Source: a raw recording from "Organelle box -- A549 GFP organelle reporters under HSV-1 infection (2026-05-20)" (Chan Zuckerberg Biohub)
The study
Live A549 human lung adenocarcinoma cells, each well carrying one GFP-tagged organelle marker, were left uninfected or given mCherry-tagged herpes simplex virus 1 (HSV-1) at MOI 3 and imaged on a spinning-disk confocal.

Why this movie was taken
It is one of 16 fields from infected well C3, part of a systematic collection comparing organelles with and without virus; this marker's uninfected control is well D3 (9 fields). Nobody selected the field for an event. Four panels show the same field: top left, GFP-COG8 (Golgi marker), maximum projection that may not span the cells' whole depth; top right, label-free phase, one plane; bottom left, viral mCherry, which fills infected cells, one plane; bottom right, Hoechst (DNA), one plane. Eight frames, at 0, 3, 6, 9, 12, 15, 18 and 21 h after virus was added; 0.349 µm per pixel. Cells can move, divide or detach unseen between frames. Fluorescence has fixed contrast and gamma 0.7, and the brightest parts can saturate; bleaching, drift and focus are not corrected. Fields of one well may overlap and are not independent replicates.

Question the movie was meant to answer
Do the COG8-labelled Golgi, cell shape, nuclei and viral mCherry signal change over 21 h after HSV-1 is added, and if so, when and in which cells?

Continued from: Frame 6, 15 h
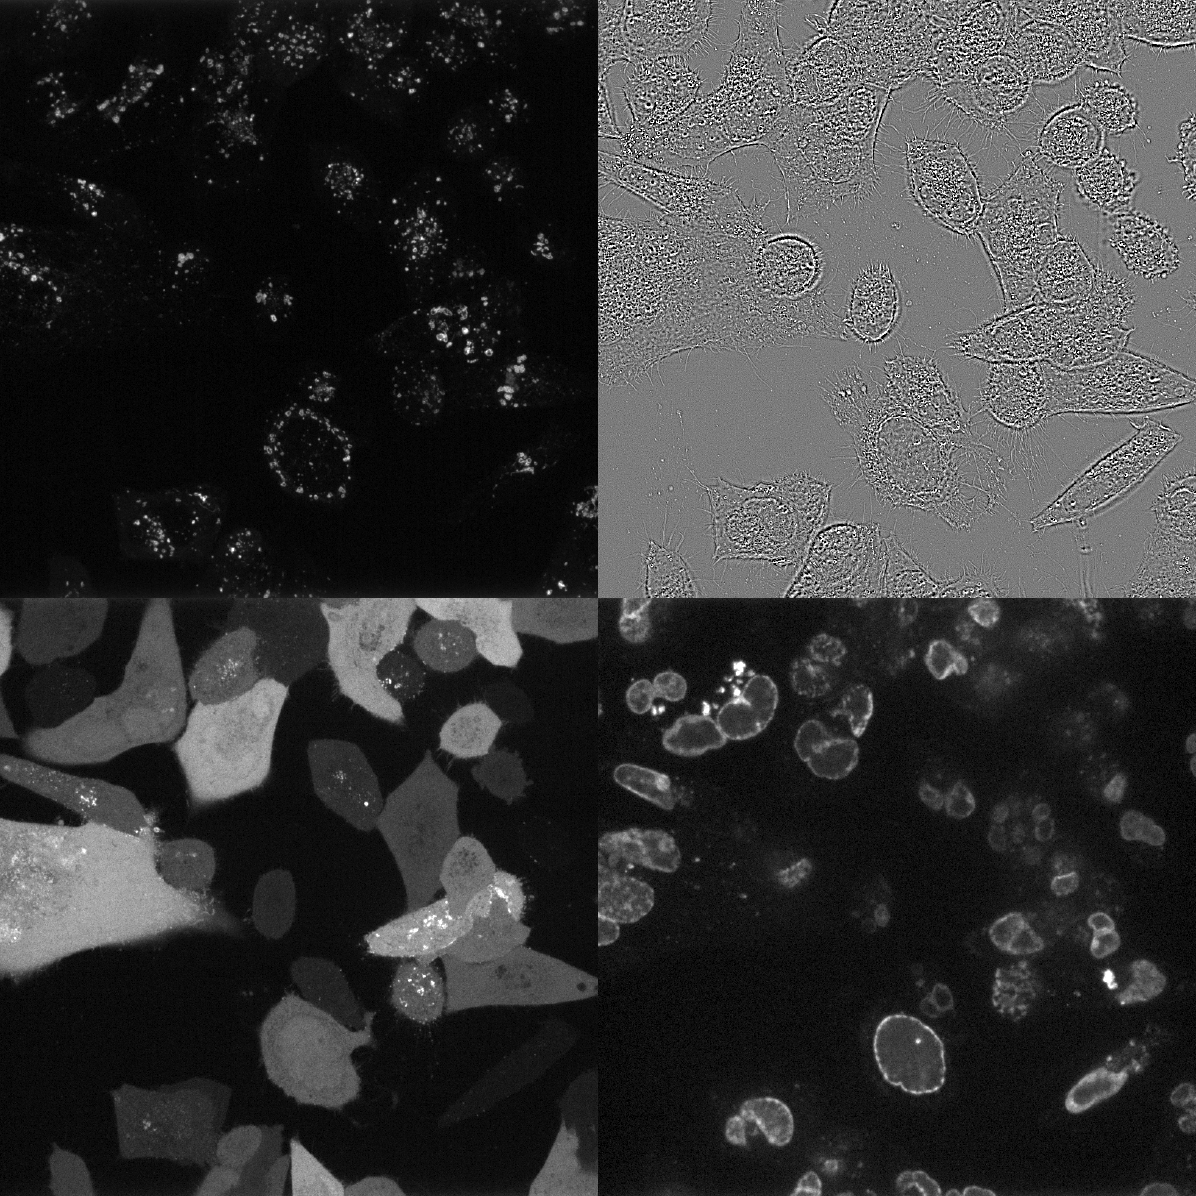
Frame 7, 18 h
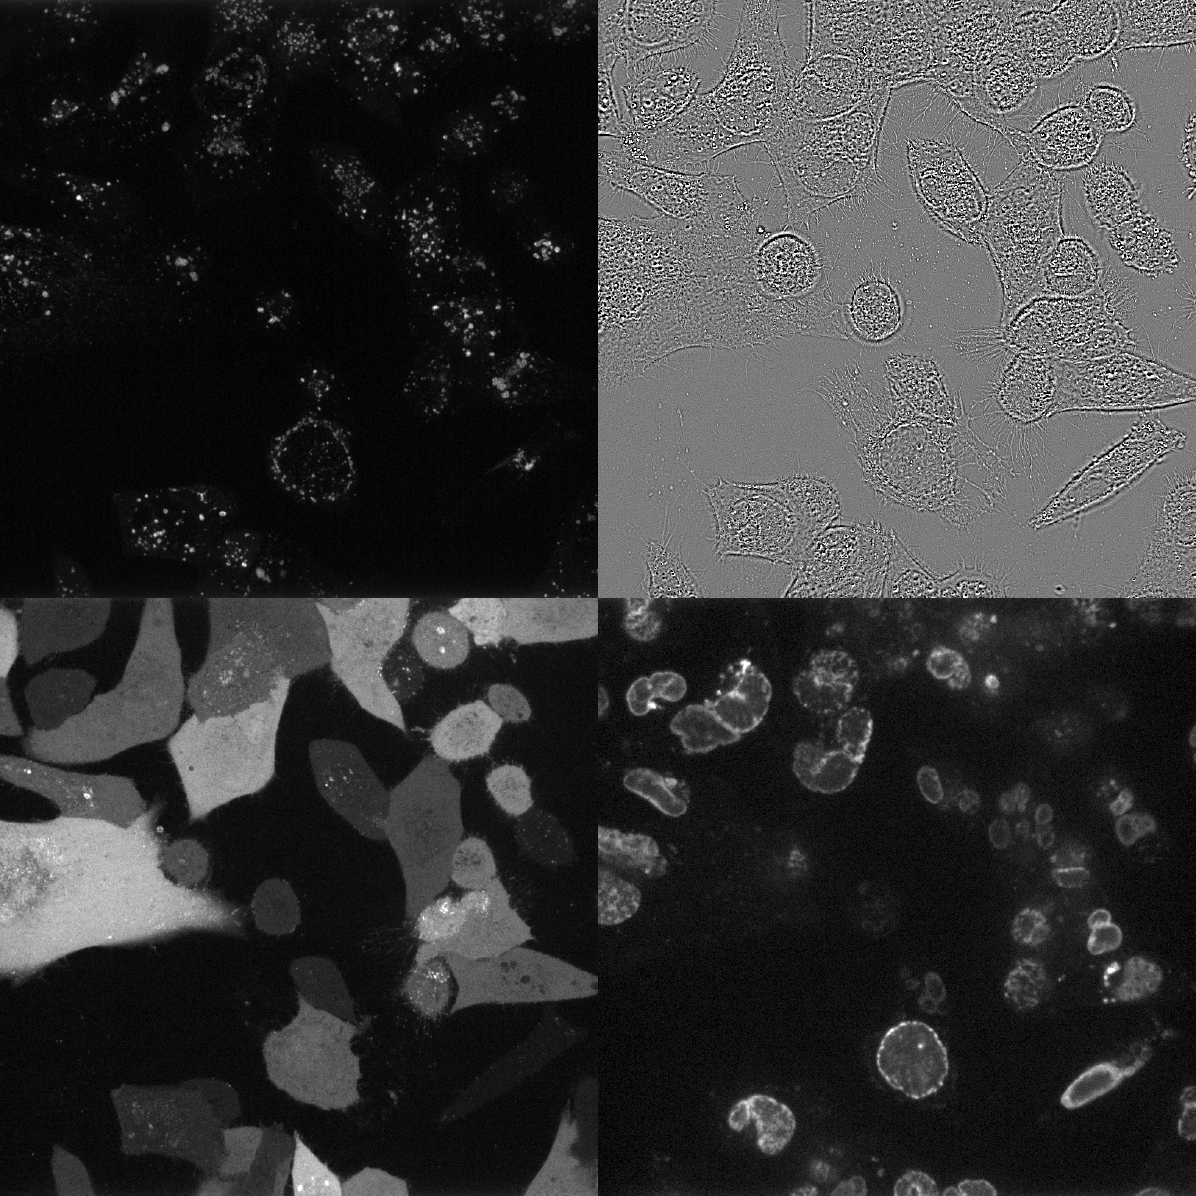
The infected cells are diverging in shape as they reach late infection. The elongated, puncta-rich cell has pulled its long arm into a compact body, leaving fine retraction fibres, and its nucleus now shows a coarse chromatin mesh like that of the rounded cell below. That lower cell has kept its mesh for 3 h without collapsing, which makes rapid apoptotic condensation less likely. Weakened adhesion and cytoskeletal change probably drive the rounding.

Late cells are catching up: two members of the small round chain brighten clearly in mCherry. In the gap cell, nuclear mCherry has fallen from about one fifth to one tenth above the cytoplasm, so the nucleus no longer stands out. The reporter may be redistributing or the nuclear barrier loosening, although a change of plane as the cell rounds could contribute; its COG8 ring persists.

Above the bright angular cell, a rounded cell's dimmer neighbour has more than doubled in mCherry and reached about three quarters of its level, leaving only a faint step between them. The rounded cell itself has hardly dimmed, so the neighbour's own viral expression explains this as well as fusion does. Other boundaries remain sharp. COG8 forms a loose ring around the rounded cell's nucleus, and no Golgi reassembles.

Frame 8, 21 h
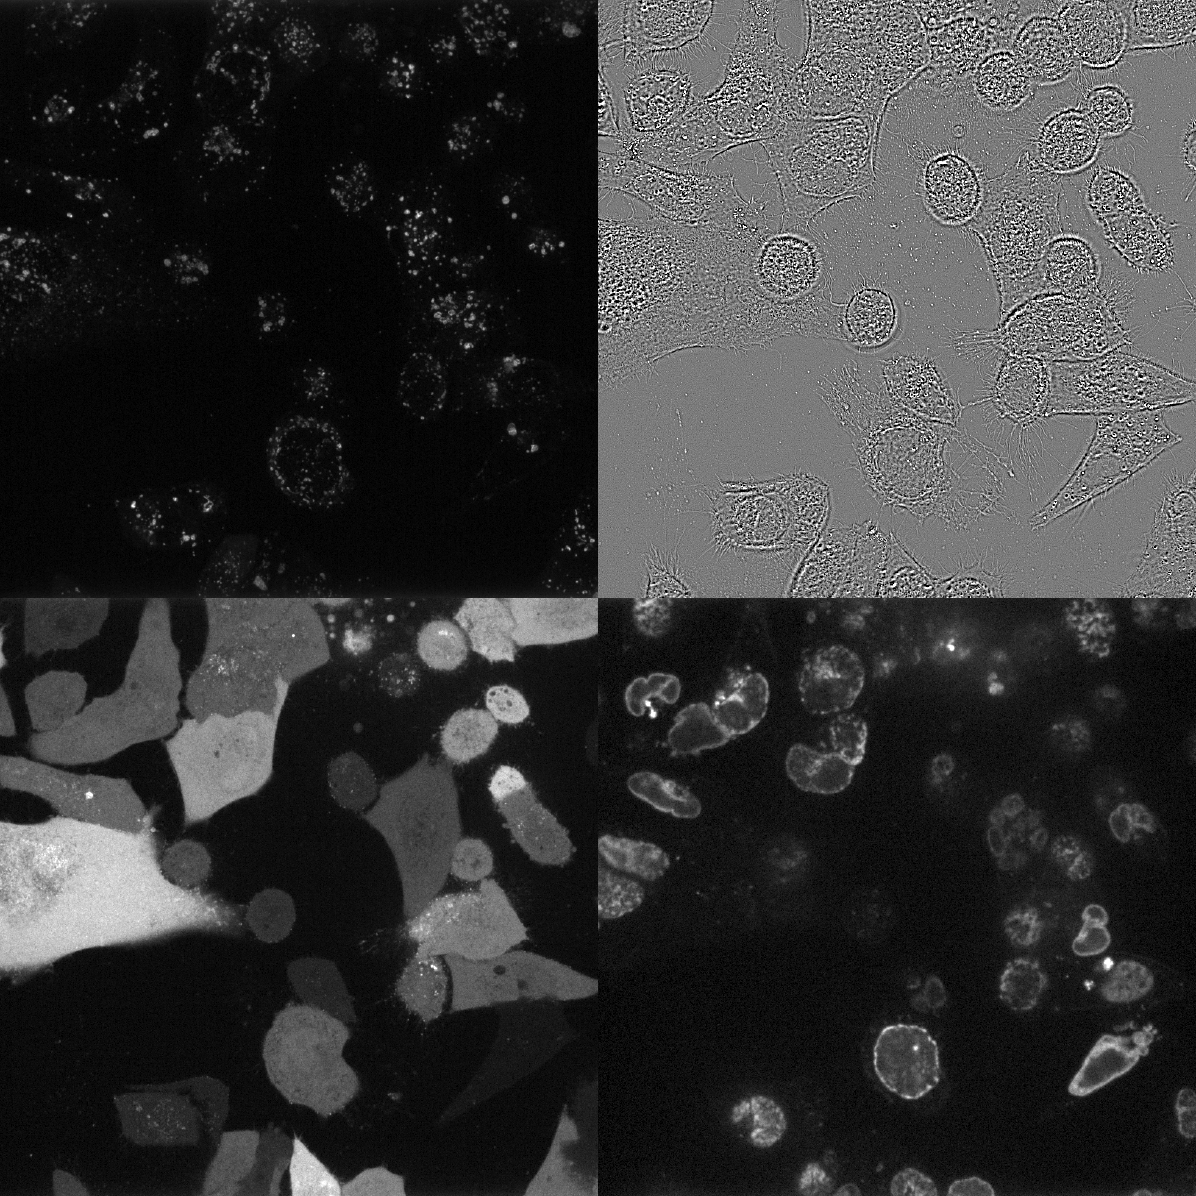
The infection is now costing cells. The strongly mCherry-positive tapering cell beside the fusion candidate has lost its filled body, leaving a bright clump, round fragments and blurred Hoechst spots where it had a rimmed nucleus. Lysis or blebbing death fits best, though detachment within the interval is possible. Rounding continues in the dim spindle cell below the bright angular one, now a small circle, while the small chain's upper cell brightens around mCherry-free holes, probably vacuoles, and its lowest cell at last fills with mCherry.

Other cells are still progressing. The barely mCherry-positive spindle near the gap cell has spread into a triangle as its COG8 cluster loosens into separate blobs, despite its wide Hoechst-poor nuclear interior. Shape and reporter level therefore remain poor guides to stage.

The fusion candidate's two parts now match in mCherry, but only because the dimmer one rose. The puncta-rich, formerly elongated cell instead dims over much of its body as its neighbour brightens slightly, and the sharp step between them becomes a shallow gradient. Mixing would do this, though overlap could too. Other boundaries stay sharp.

COG8 stays in scattered puncta, with no compact Golgi regained. In uninfected D3 fields the sheet is closed and compact Golgi remain the rule at 21 h, so lasting Golgi breakup and retraction belong to the infected well rather than to time in culture.

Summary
HSV-1 replicates in the nucleus and relies on the secretory pathway for its glycoproteins and envelope. At 0 h, most A549 cells held a compact COG8-labelled Golgi beside a chromatin-filled nucleus, without detectable mCherry. By 3 h, cells were retracting widely and at least four carried trace mCherry; only the gap cell's Golgi had clearly broken up. At 6 h, several cells expressed mCherry, the gap cell's chromatin formed a rim, as expected if viral replication compartments displace it, and three nuclei shared one mCherry-filled outline. Expression spread through 9 h and reached most cells by 12 h, when COG8 was mostly puncta. From 15 to 18 h, Hoechst-poor chambers merged in some nuclei, while others formed coarse chromatin meshes. The gap cell's Golgi fragments ringed its nucleus as its body shrank. Many cells rounded, probably through weakened adhesion and cytoskeletal change, though some stayed spread. By 21 h, one strongly positive cell had disintegrated or detached, and no compact Golgi had been regained.

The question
All four features change. mCherry is just detectable in at least four cells at 3 h, clear in several at 6 h and present in most by 12 h. Golgi breakup begins in the gap cell at 3 h, largely follows infection at 6 and 9 h, and persists to 21 h. Chromatin rims are clear at 6 h and widespread by 12 h. Retraction starts by 3 h even in cells without detectable mCherry. In the three D3 fields examined, two of which appear to overlap, gaps close, Golgi stay compact outside apparent divisions, and nuclei keep their chromatin. Two other C3 fields show the same Golgi breakup and nuclear rims as this one. The changes therefore go with infection, including the retraction that precedes visible reporter, although one well per condition cannot exclude a well effect. COG8 signal falls by about 60% here but by roughly a quarter or less in D3, so bleaching can explain only part of the dimming. The 3 h interval leaves the order of events within each cell uncertain.

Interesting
1. Nuclear remodelling can outrun the reporter. The triangular cell had chambers at 9 h with faint mCherry, and the spindle near the gap cell stayed dim at 21 h despite a wide Hoechst-poor interior. Promoter timing or stalled late expression could explain this. I am fairly confident of the mismatch; staining for ICP8 and a late protein would test it.

2. The gap cell's nuclear cross-section grew from about 330 µm² at 0 h to 410 at 9 h and 590 at 15 h, then shrank to about 510 and rounded by 21 h. Its nuclear mCherry excess, about a fifth at 12 and 15 h, halved by 18 h. In Vero cells nuclear volume also rises by 12 h (PMC6832731). Compartment growth followed by barrier loosening is possible; confidence is moderate for the growth and low for the barrier, from one plane. Z-stacks with a lamin marker and a nuclear import reporter would help.

3. Fusion may be local. The strongest case is at 6 h, when a cell outlined around one nucleus at 3 h had become one evenly filled outline around three nuclei with a bridging Golgi; confidence is moderate. The puncta-rich cell and its neighbour at 21 h are weaker: one dimmed as the other brightened slightly, but overlap or retraction could mimic this. The 18 h candidate is weakest, because its dim partner rose without its neighbour falling. Wild-type HSV-1 rarely fuses cells (PMC5962101), so this needs proof: mixing cells with two cytoplasmic dyes, with and without gB-blocking antibody, would test it.

